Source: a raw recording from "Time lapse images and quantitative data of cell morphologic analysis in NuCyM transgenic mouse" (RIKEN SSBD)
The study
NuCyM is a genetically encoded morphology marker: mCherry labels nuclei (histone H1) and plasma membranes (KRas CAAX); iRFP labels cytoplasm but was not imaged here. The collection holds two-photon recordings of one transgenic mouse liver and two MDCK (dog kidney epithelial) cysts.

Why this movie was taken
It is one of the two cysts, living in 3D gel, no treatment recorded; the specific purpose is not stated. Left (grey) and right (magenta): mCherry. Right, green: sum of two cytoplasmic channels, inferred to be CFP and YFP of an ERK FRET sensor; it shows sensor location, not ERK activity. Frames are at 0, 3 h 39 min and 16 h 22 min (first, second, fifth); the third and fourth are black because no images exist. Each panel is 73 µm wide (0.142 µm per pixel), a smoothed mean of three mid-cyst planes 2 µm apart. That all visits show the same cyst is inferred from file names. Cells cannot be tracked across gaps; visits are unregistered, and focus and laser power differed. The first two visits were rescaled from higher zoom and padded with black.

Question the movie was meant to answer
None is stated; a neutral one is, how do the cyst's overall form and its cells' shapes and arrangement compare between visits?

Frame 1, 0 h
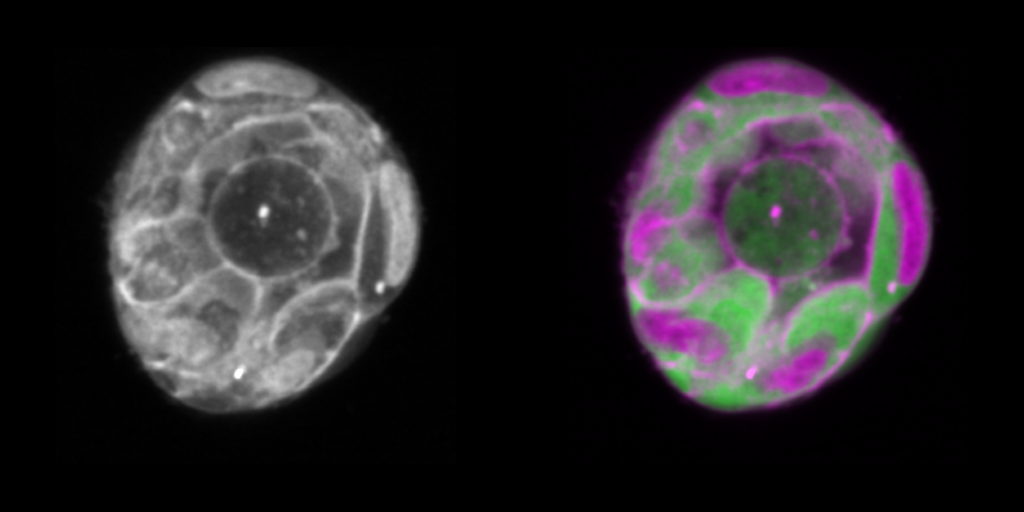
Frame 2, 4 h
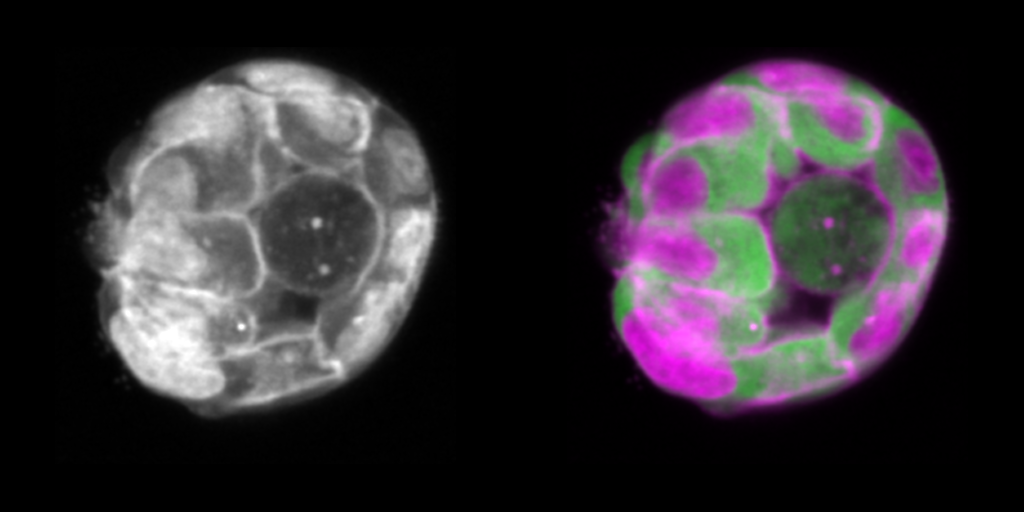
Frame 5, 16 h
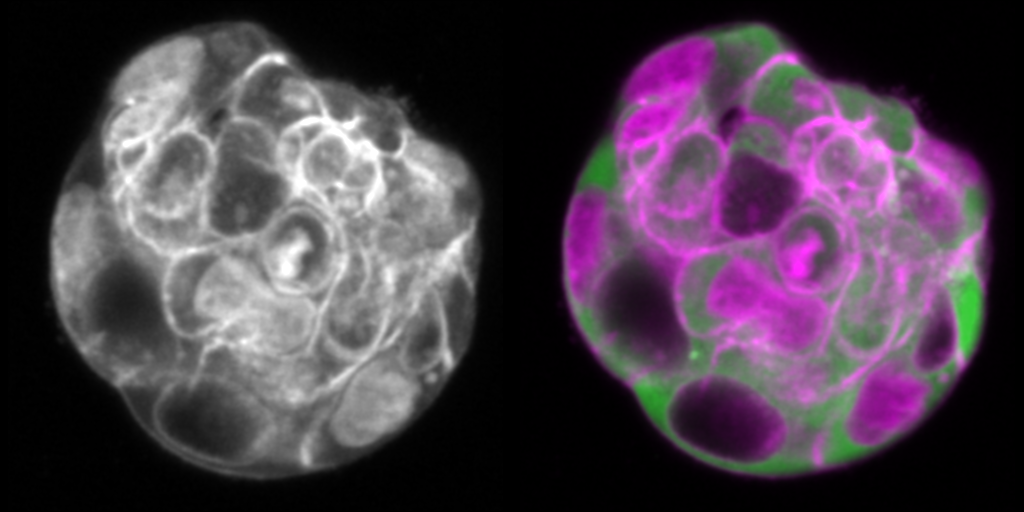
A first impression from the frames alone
Compact chromatin-like mass inside a double-membraned body: candidate cell-in-cell. Seen: a roughly 12 µm body holds a bright, irregular mCherry mass surrounded by a sensor-poor rim, and two membrane outlines run concentrically around much of it. Known: engulfed dying cells and entotic cells both give nested membranes, and condensed chromatin concentrates histone label. Inference: a neighbour has taken up a dying cell, or a live cell has invaded a neighbour. If so, interior cells may remain in the cyst by being engulfed rather than being cleared into a lumen. The plane is a three-slice mean, so stacked cells could imitate concentric membranes.

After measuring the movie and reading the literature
Round cell with clumped chromatin, enclosure unproven
In one kidney-cell cyst at 16 hours, one small round body with condensed DNA has a second membrane outline around most but not all of it, and the averaged picture cannot show whether a neighbour has swallowed it or merely lies against it.

The test this claim needs is whether the body is closed off inside a host cell. It cannot be run: the image is a mean of three planes 2 um apart, with no death marker and no time series. What follows rests on one body, in one of two cysts, at one of three visits.

The body is real. It is round, about 11 um across, with its outline found at 30 of 36 angles. The chromatin mass inside is compact, irregular and off-centre, at least 1.6-2.2 times as bright as interphase nuclei nearby, and clipped. Its rim is not empty: it carries about 0.7 of the sensor of neighbouring cytoplasm.

The second outline is partial. It appears at 22 of 36 angles, falling to 17 and 12 under stricter peak criteria, and sensor peaks between the lines at only 10. At 8 angles, mostly facing the angular cavity, a single line is seen. I first took this as evidence against enclosure. The check weakens that: the line there is broader (1.5-2.1 um at 210-250 degrees) than elsewhere (median 0.7 um), and a blur model shows that a host wall of about 0.4-0.6 um could hide in it. Enclosure is therefore neither shown nor excluded.

Averaging could have produced the picture. One membrane alone did not give double lines in simulation, but two stacked cells gave lines 1.5-2 um apart, as observed, although with a dimmer outer line than is seen. Nested outlines are also common in this crowded frame: two other places score 14 and 11 of 36 against 11 for the body.

Division remains open. The other cyst's metaphase cell is larger, and sensor over its plate is 0.91 of cytoplasm, against 0.69 over this mass. But cytoplasmic mCherry is no different, and whole-body signal is close to one interphase nucleus, so neither loss of chromatin nor death is established.

My best reading, by inference, is a rounded, probably dying cell beside a small cavity, bordered elsewhere by neighbours (about 0.4). Engulfment (0.2), division (0.2), stacking alone (0.1) and entosis (0.05) all survive.

The record does not mention it and no paper was found. Apoptotic removal of central cells in MDCK cysts is published (PMC4632301), as is uptake of dying neighbours by epithelial cells (PMC13181137). What would be new, such uptake within an MDCK cyst, is not shown here. The original single slices would decide it.

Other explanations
1. Engulfed dying cell, true cell-in-cell (about 0.2). For: double line at 22/36 angles, cytoplasm between at 10/36, broad cavity-side line that could hide a thin wall. Against: no resolved wall at 8/36 angles; part of the outer line at 60-150 degrees looks like the boundary of the lobed-nucleus neighbour (by eye).
2. Mitotic or just-divided cell (about 0.2). For: the metaphase plate in the other cyst is equally compact and clipped, and cytoplasmic mCherry relative to nuclei is similar, about 0.5. Against: small body; irregular off-centre mass; sensor over the mass is 0.69 of the rim against 0.91 over the plate. N = 1 control, in another cyst. A telophase daughter or tilted plate is not excluded.
3. Two stacked or overlapping cells, projection alone (about 0.1). For: two simulated stacked spheres averaged over three planes gave two lines 1.5-2 um apart in 3 of 4 settings, matching the observed gap. Against: the simulated outer line was only 0.3-0.5 as bright, while the observed lines are often similar. One single membrane alone gave no double line in 15 settings.
4. Live-cell entosis (about 0.05). For: rounded body. Against: chromatin condensation, reduced sensor. Late entotic death would look like rival 1.
Remainder about 0.05: anything else.

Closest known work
Nearest opened: PMC4632301 (search-term passages): MDCK cysts; apoptosis removes central cells in lumen formation, ANO6 knockdown reduces apoptosis and leaves central cells. Same: dying interior cells in MDCK cysts. Differs: no engulfment in the passages read. Left as new: only the uptake of such a cell by a neighbour, which is not shown here.
PMC13181137 (opened, passages): prostate epithelial cells engulf apoptotic neighbours, in LAMP1 vesicles. Same: proposed process. Differs: mouse prostate after castration, with death markers.
PMC5505699 (opened, passages): mitotic entosis in adherent human epithelial cells after Cdc42 depletion. Same: cell-in-cell starting from a rounded cell. Differs: perturbed 16HBE/MCF7 cells.
PMC9102690 (opened for word search, no match for MDCK or kidney): entosis review.
PMC5712531 (not opened; abstract): epithelial cells as non-professional phagocytes.
PMC3527519 (not opened; abstract): luminal cell accumulation in MDCK cysts after Chimaerin depletion plus HGF.

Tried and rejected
Cavity-side single line as proof of non-enclosure: withdrawn, because the line is broad and a 0.4-0.6 um wall could hide in it.
Cytoplasmic mCherry as a mitosis test: about 0.5 of nuclei in both cells, uninformative.
Integrated chromatin as DNA content: clipped, and the whole-body value is close to one nucleus.
Brightness scan for compact masses: failed its positive control.
One membrane seen in three planes as the source of double lines: not reproduced; two stacked cells do reproduce them.
Sphere in the lumen at frames 1-2 as a control for the gap: lines ambiguous, not used.

